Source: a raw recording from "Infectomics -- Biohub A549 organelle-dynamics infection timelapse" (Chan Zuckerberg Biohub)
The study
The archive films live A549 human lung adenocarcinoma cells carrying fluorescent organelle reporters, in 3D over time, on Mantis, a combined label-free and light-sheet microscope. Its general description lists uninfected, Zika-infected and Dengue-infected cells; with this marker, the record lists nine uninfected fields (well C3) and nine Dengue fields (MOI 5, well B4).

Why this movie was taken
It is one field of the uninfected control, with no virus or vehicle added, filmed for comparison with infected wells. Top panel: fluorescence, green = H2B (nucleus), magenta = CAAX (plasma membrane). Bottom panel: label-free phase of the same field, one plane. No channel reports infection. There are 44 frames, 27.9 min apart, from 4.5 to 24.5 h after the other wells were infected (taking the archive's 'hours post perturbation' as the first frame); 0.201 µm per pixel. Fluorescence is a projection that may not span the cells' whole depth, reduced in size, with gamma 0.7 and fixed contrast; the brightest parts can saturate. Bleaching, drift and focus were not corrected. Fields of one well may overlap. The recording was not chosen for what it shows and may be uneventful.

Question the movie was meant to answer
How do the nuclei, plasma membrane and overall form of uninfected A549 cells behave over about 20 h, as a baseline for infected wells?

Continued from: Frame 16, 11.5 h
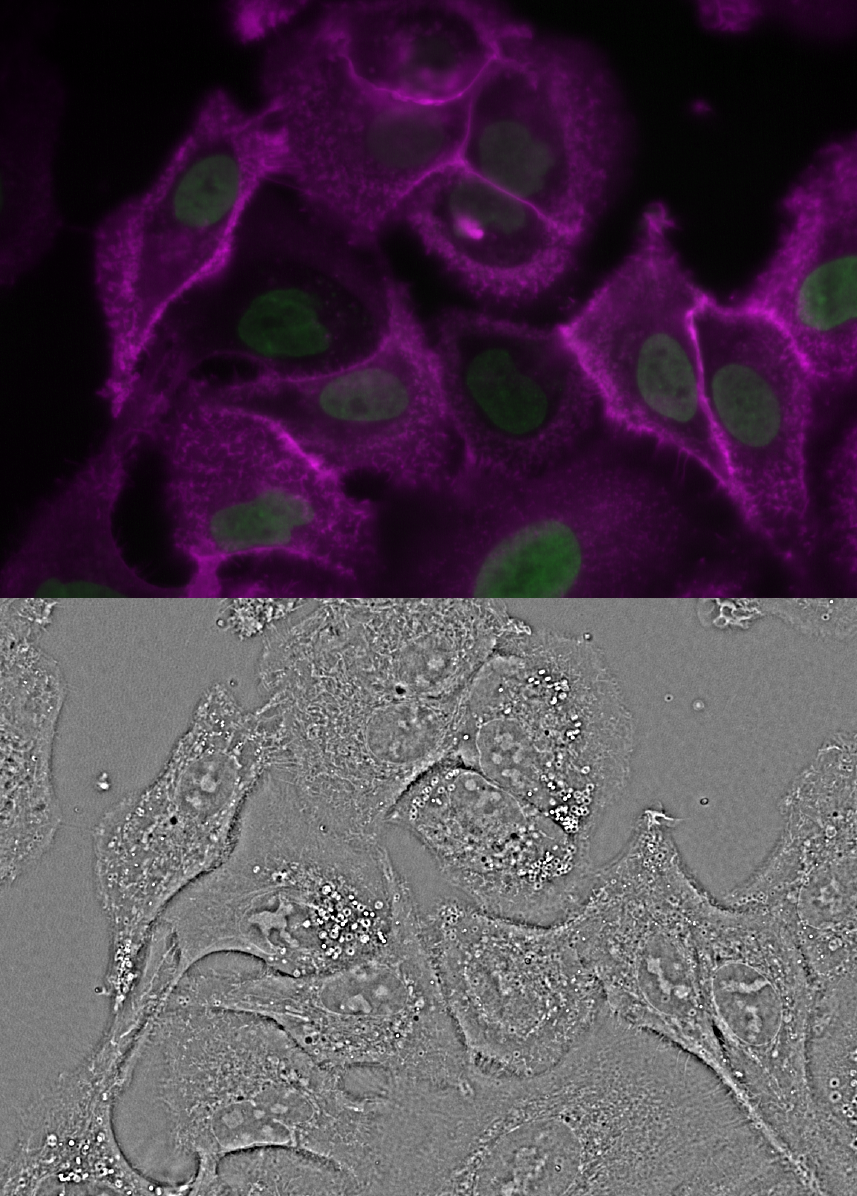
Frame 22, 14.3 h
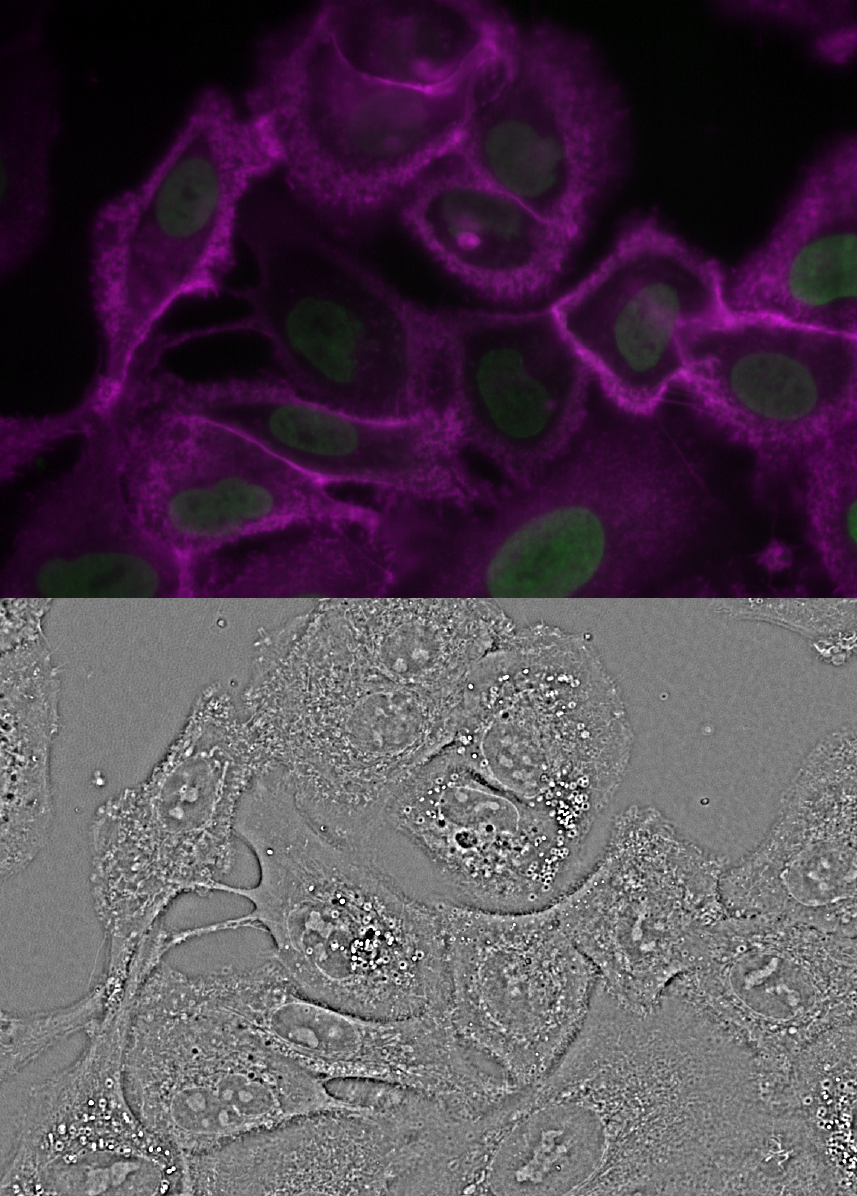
The sister-like pair pulls apart again, though strands still join it. The left partner releases the shared taper first, leaving a fan of retraction fibres by 12.4 h; the right partner draws its part in after 13.3 h, leaving a faint thread. Their long border shrinks to a patch at the upper corner and fine strands below, while the right nucleus turns horizontal, probably following its cell's new axis. The left partner becomes compact with a CAAX-rich rim, but its chromatin stays decondensed, so this is not mitotic rounding.

The granule-rich, weakly labelled cell is pulling away from the elongated cell. Smooth concave edges between persistent bridges suggest contractile tension against remaining adhesions. Below, the gap beside the lobed nucleus closes as surrounding margins spread. A new cell process, tipped by a ruffled knob, enters from the left by 13.3 h and meets the elongated cell's tail by 14.3 h.

The compact juxtanuclear CAAX spot now overlies a dark inclusion in phase, making a late endosome or lysosome as plausible as Golgi.

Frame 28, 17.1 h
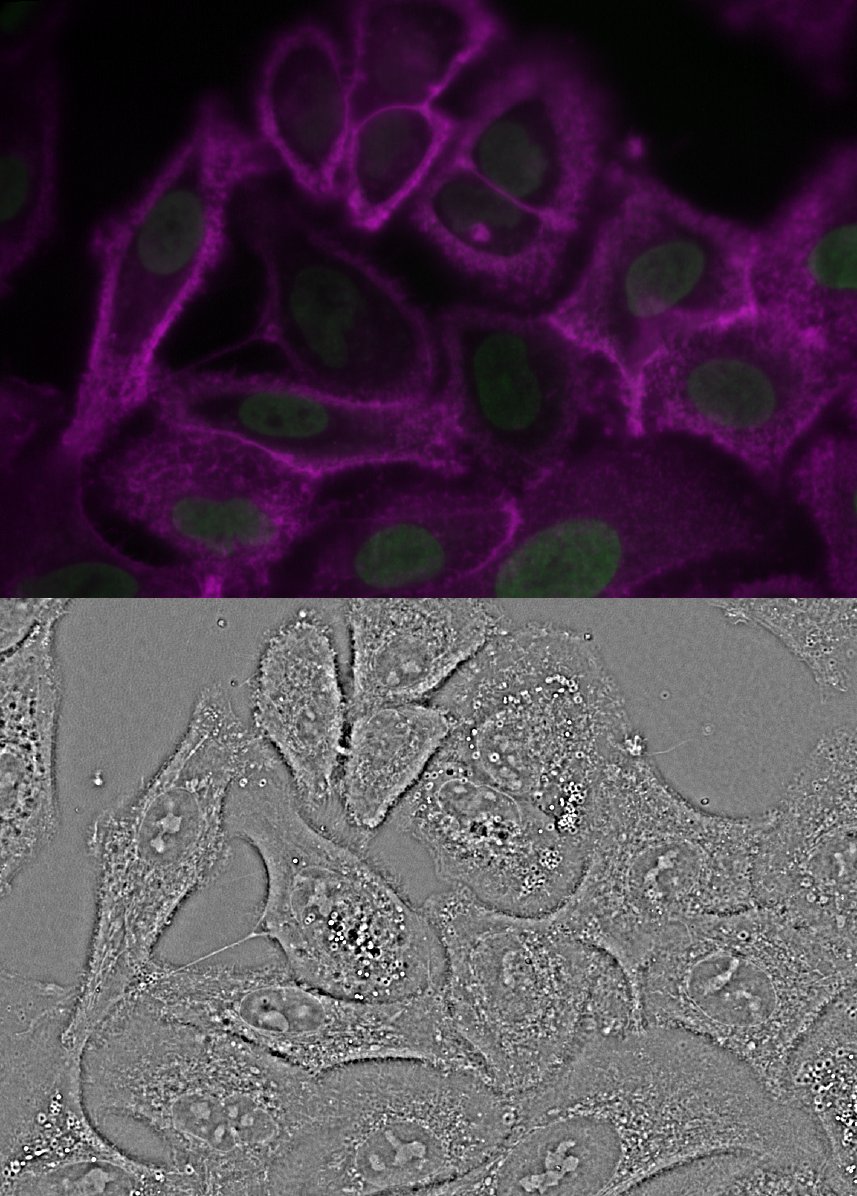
An uninfected cell divides here, the first mitosis seen in this field. The weakly H2B-labelled cell at the top is still spread with a smooth nucleus at 15.2 h. By 15.7 h its margin has drawn in and its dim chromatin has condensed into clumps; at 16.1 h it is a sphere ringed by radial retraction fibres, with chromatin gathered in a narrow bar, probably a metaphase plate seen edge-on. By 16.6 h two CAAX-bounded daughters lie side by side, each with one chromatin mass, so segregation and furrowing took under half an hour. Myosin-driven cortical tension probably rounds the cell, while its fibres retain substrate anchorage. A juxtanuclear CAAX spot in the mother at 15.7 h is not visible in the sphere, as expected of an organelle dispersing in mitosis, though it may have left the imaged depth. A bright phase spot persists between the respreading daughters at 17.1 h, probably a midbody, so abscission may be unfinished.

The sister-like pair rebuilds its border as the compact left partner respreads, so the parting noted at 14.3 h was again temporary. The granule-rich cell keeps one thin tether to its left. The other juxtanuclear CAAX spot, in the lower ragged-nucleus cell, appears ring-shaped at 15.2–15.7 h, favouring a membrane-bound vacuole or late endosome over Golgi.

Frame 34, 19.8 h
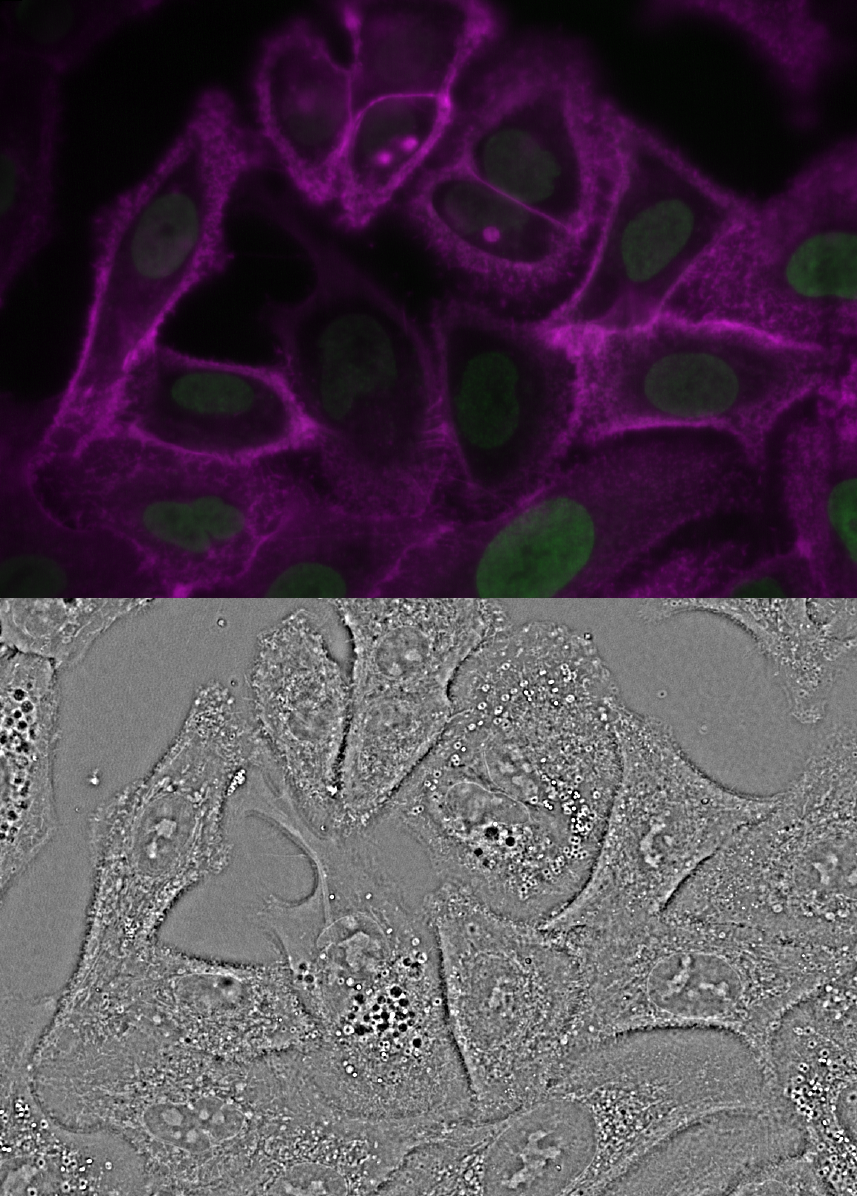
The granule-rich cell is migrating into its neighbours' territory. Its left tether holds until 18.9 h and is gone by 19.4 h, its body and dark inclusions shift downward, and a rear process stretches behind it, thinning to a forked tail by 19.8 h. This looks like a polarised cell whose rear adhesions release late. Its nucleus is notched where the inclusions crowd against it, probably by mechanical pressure. The narrow cell beneath it keeps its right-hand process until about 19.4 h, then shortens as the granule-rich cell occupies its path, leaving faint strands. Displacement or overlap are both possible; the projection cannot separate them.

The sister-like pair remodels its contact quickly. Its folded border breaks into angled ridges at 17.5–18.0 h, then straightens by 18.5 h and holds as both cells elongate, probably under junctional tension.

The new daughters stay closely apposed, and the probable midbody is still a bright phase spot in their cleft at 19.8 h, over 3 h after furrowing, so abscission or remnant removal is slow. One daughter gains juxtanuclear CAAX spots from 18.0 h, two by 18.5 h, perhaps endosomes or Golgi reassembling after mitosis. The older juxtanuclear spot remains over its dark inclusion, and no further mitosis appears.

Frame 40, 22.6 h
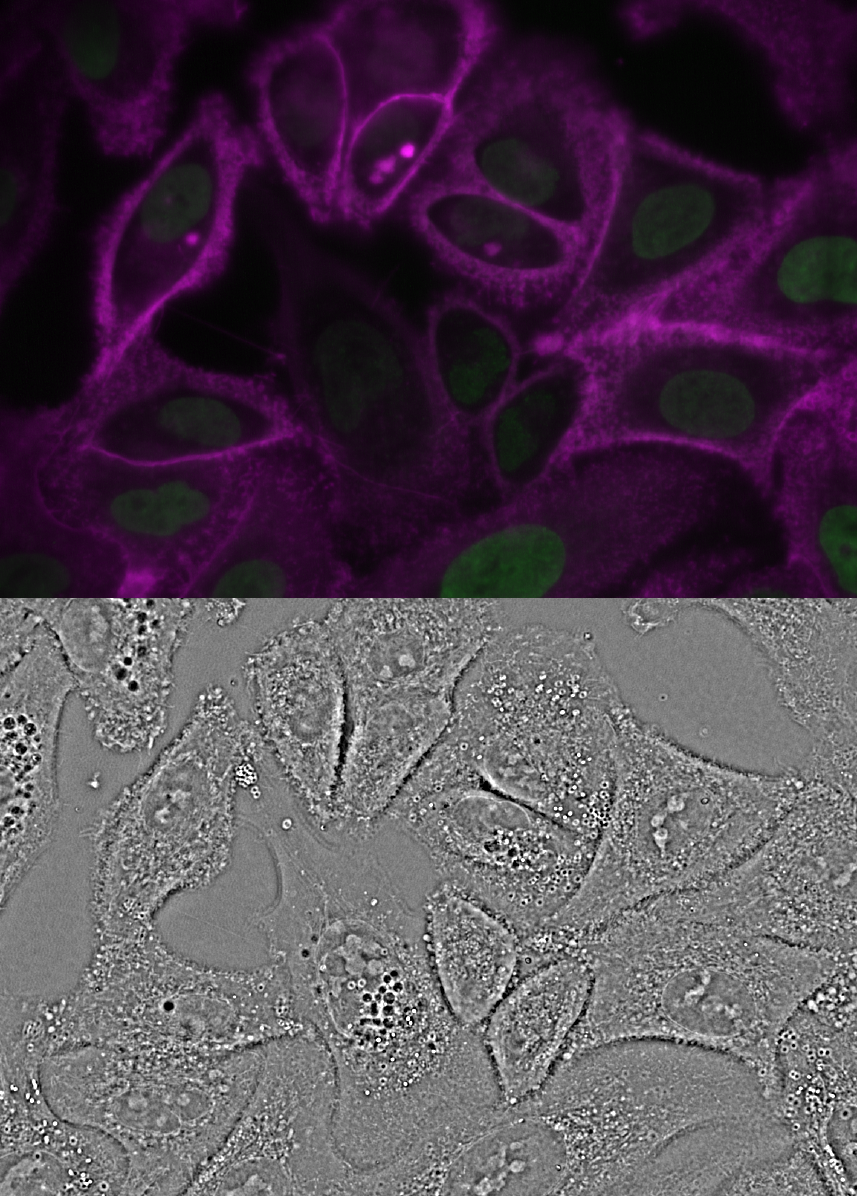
A second uninfected cell divides, the notched-nucleus cell beside the granule-rich cell, and here H2B shows chromosome segregation clearly. Its nucleus is still whole at 20.3 h; by 20.8 h chromatin has condensed into irregular clumps as the margin draws in, leaving retraction fibres. By 21.2 h the rounded cell holds two separate chromatin bars, consistent with anaphase, and by 21.7 h two CAAX-bounded daughters adjoin. Entry to furrowing thus took under about 1.5 h, with no obvious lagging chromatin at this resolution. The daughters then elongate and their chromatin spreads, probably as it decondenses and nuclear envelopes re-form, though they remain compact at 22.6 h. Between the first-division daughters, the probable midbody fades after 20.8 h and is gone by 21.2 h, over 4 h after furrowing, so it has probably been released or internalised.

The left-hand spindle-shaped cell withdraws its lower tail, fraying into strands at 21.2 h, and shows a juxtanuclear CAAX spot from 22.2 h. Such spots persist in one earlier daughter too, so they arise without virus and are not by themselves an infection marker. A granule-bearing cell also migrates in at upper left.

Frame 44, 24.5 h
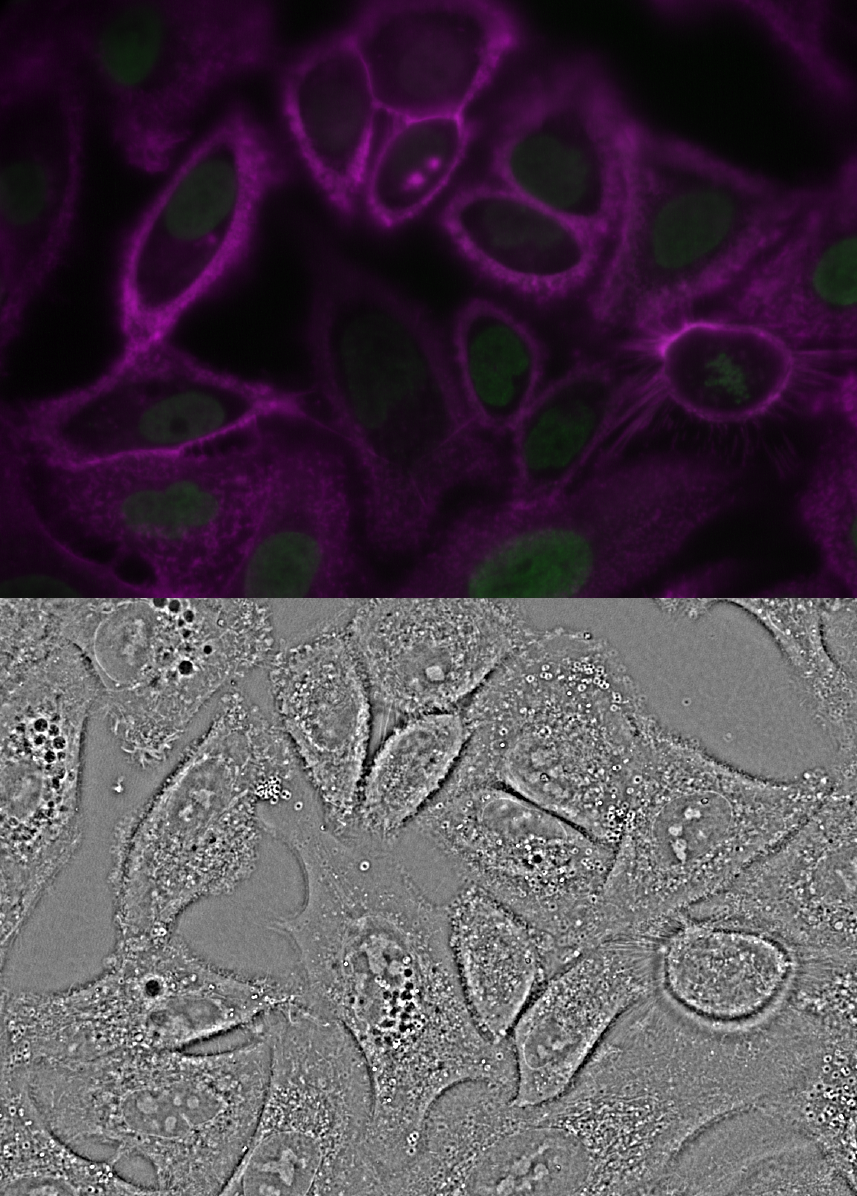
A third uninfected cell enters mitosis, the right partner of the sister-like pair. At 24.0 h it is still spread with a whole nucleus, though the CAAX-rich ridge along its upper contact has been fading since 22.6 h. By 24.5 h it is a near-sphere with radial retraction fibres marking its former territory, and its chromatin is an irregular, branched clump without a clear plate. This suggests prometaphase, so rounding and most visible condensation took under half an hour; the recording ends before its outcome is known. Its partner stays in interphase.

The second mitosis's daughters re-enter interphase: their H2B becomes smoother and fills rounder nuclei, one still notched, showing that recent division can leave a nuclear indentation. CAAX spots persist in one first-division daughter but fade in the left-hand spindle-shaped cell, by turnover or focus change. In the narrow cell below it, one round phase-dark inclusion enlarges from about 2 µm at 23.1 h to 3 µm at 24.0 h, a vacuole or fusing lipid droplet arising without virus.

Across 20 h, this field shows reversible contacts, three mitotic entries and no clear cell death, but one field cannot set a rate.

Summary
These uninfected A549 cells form a loose epithelial sheet in which protrusion, contraction and adhesion are constantly renegotiated, presumably through actin and myosin, which are unlabelled. From 4.5 h, free edges ruffled, withdrew and re-advanced within one or two frames. The sister-like pair partly separated at 9.2 h, realigned by 11.5 h, lost most of its border by 14.3 h and rebuilt it by 17.1 h. From about 17 to 20 h, the granule-rich cell migrated among its neighbours, releasing its tether by 19.4 h.

Mitosis appeared only in the second half. A weakly labelled cell condensed its chromatin at 15.7 h, was round with a probable metaphase plate at 16.1 h and had divided by 16.6 h; its probable midbody lasted until about 20.8 h. The notched-nucleus cell condensed chromatin at 20.8 h, was in apparent anaphase at 21.2 h and had divided by 21.7 h. The sister-like pair's right partner rounded with condensed chromatin at 24.5 h. Daughters stayed adherent and compact, and no resident cell clearly died.

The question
The movie answers the question partly. Uninfected cells stay adherent and motile, remake contacts, tolerate irregular nuclei, and can round and divide normally. Frames at 4.5–5.9 h show rapid edge remodelling, 9.2–17.1 h contact loss and repair, 15.7–17.1 and 20.8–22.6 h division, and 24.5 h mitotic rounding that should not be mistaken for virus-induced rounding. Round phase-dark inclusions also enlarge without virus, one from about 1 µm at 21.7 h to 3 µm at 24.0 h, so they are not by themselves a sign of infection.

It cannot give rates of division or death from one field with cells entering and leaving. Both reporters dim, and CAAX shifts from surface puncta to cell rims, so bleaching and focus change prevent a quantitative baseline. Nor does it show how infected cells differ.

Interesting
1. The granule-rich cell's nucleus changes shape without mitosis: ragged at 4.5 h, smoothest at about 11–14 h, then notched again by 17.5–19 h on the side where inclusions crowd it. Granules may dent it, as lipid droplets do in hepatocytes (PMC10120019). Confidence is moderate, because early saturation and focus change affect outlines. Test: 3D imaging with lamin and lipid-droplet labels, altering droplet load.

2. Juxtanuclear CAAX spots persist for hours without virus. One becomes a ring over a dark inclusion, favouring a vacuole or late endosome. Another, in the first dividing cell, is not visible in the rounded cell, and spots appear in one daughter about 1.5 h after furrowing, as Golgi or endosomes reassembling after mitosis would. The spots are fairly certain, their identities are not, and they may differ. Test: co-image LAMP1, Rab11 and a Golgi marker.

3. Only one of the sister-like partners enters mitosis by 24.5 h, while the other stays in interphase. If they are sisters, their cell cycles have diverged; kinship is unproven, so confidence is low. Test: longer lineage tracking with a FUCCI reporter.

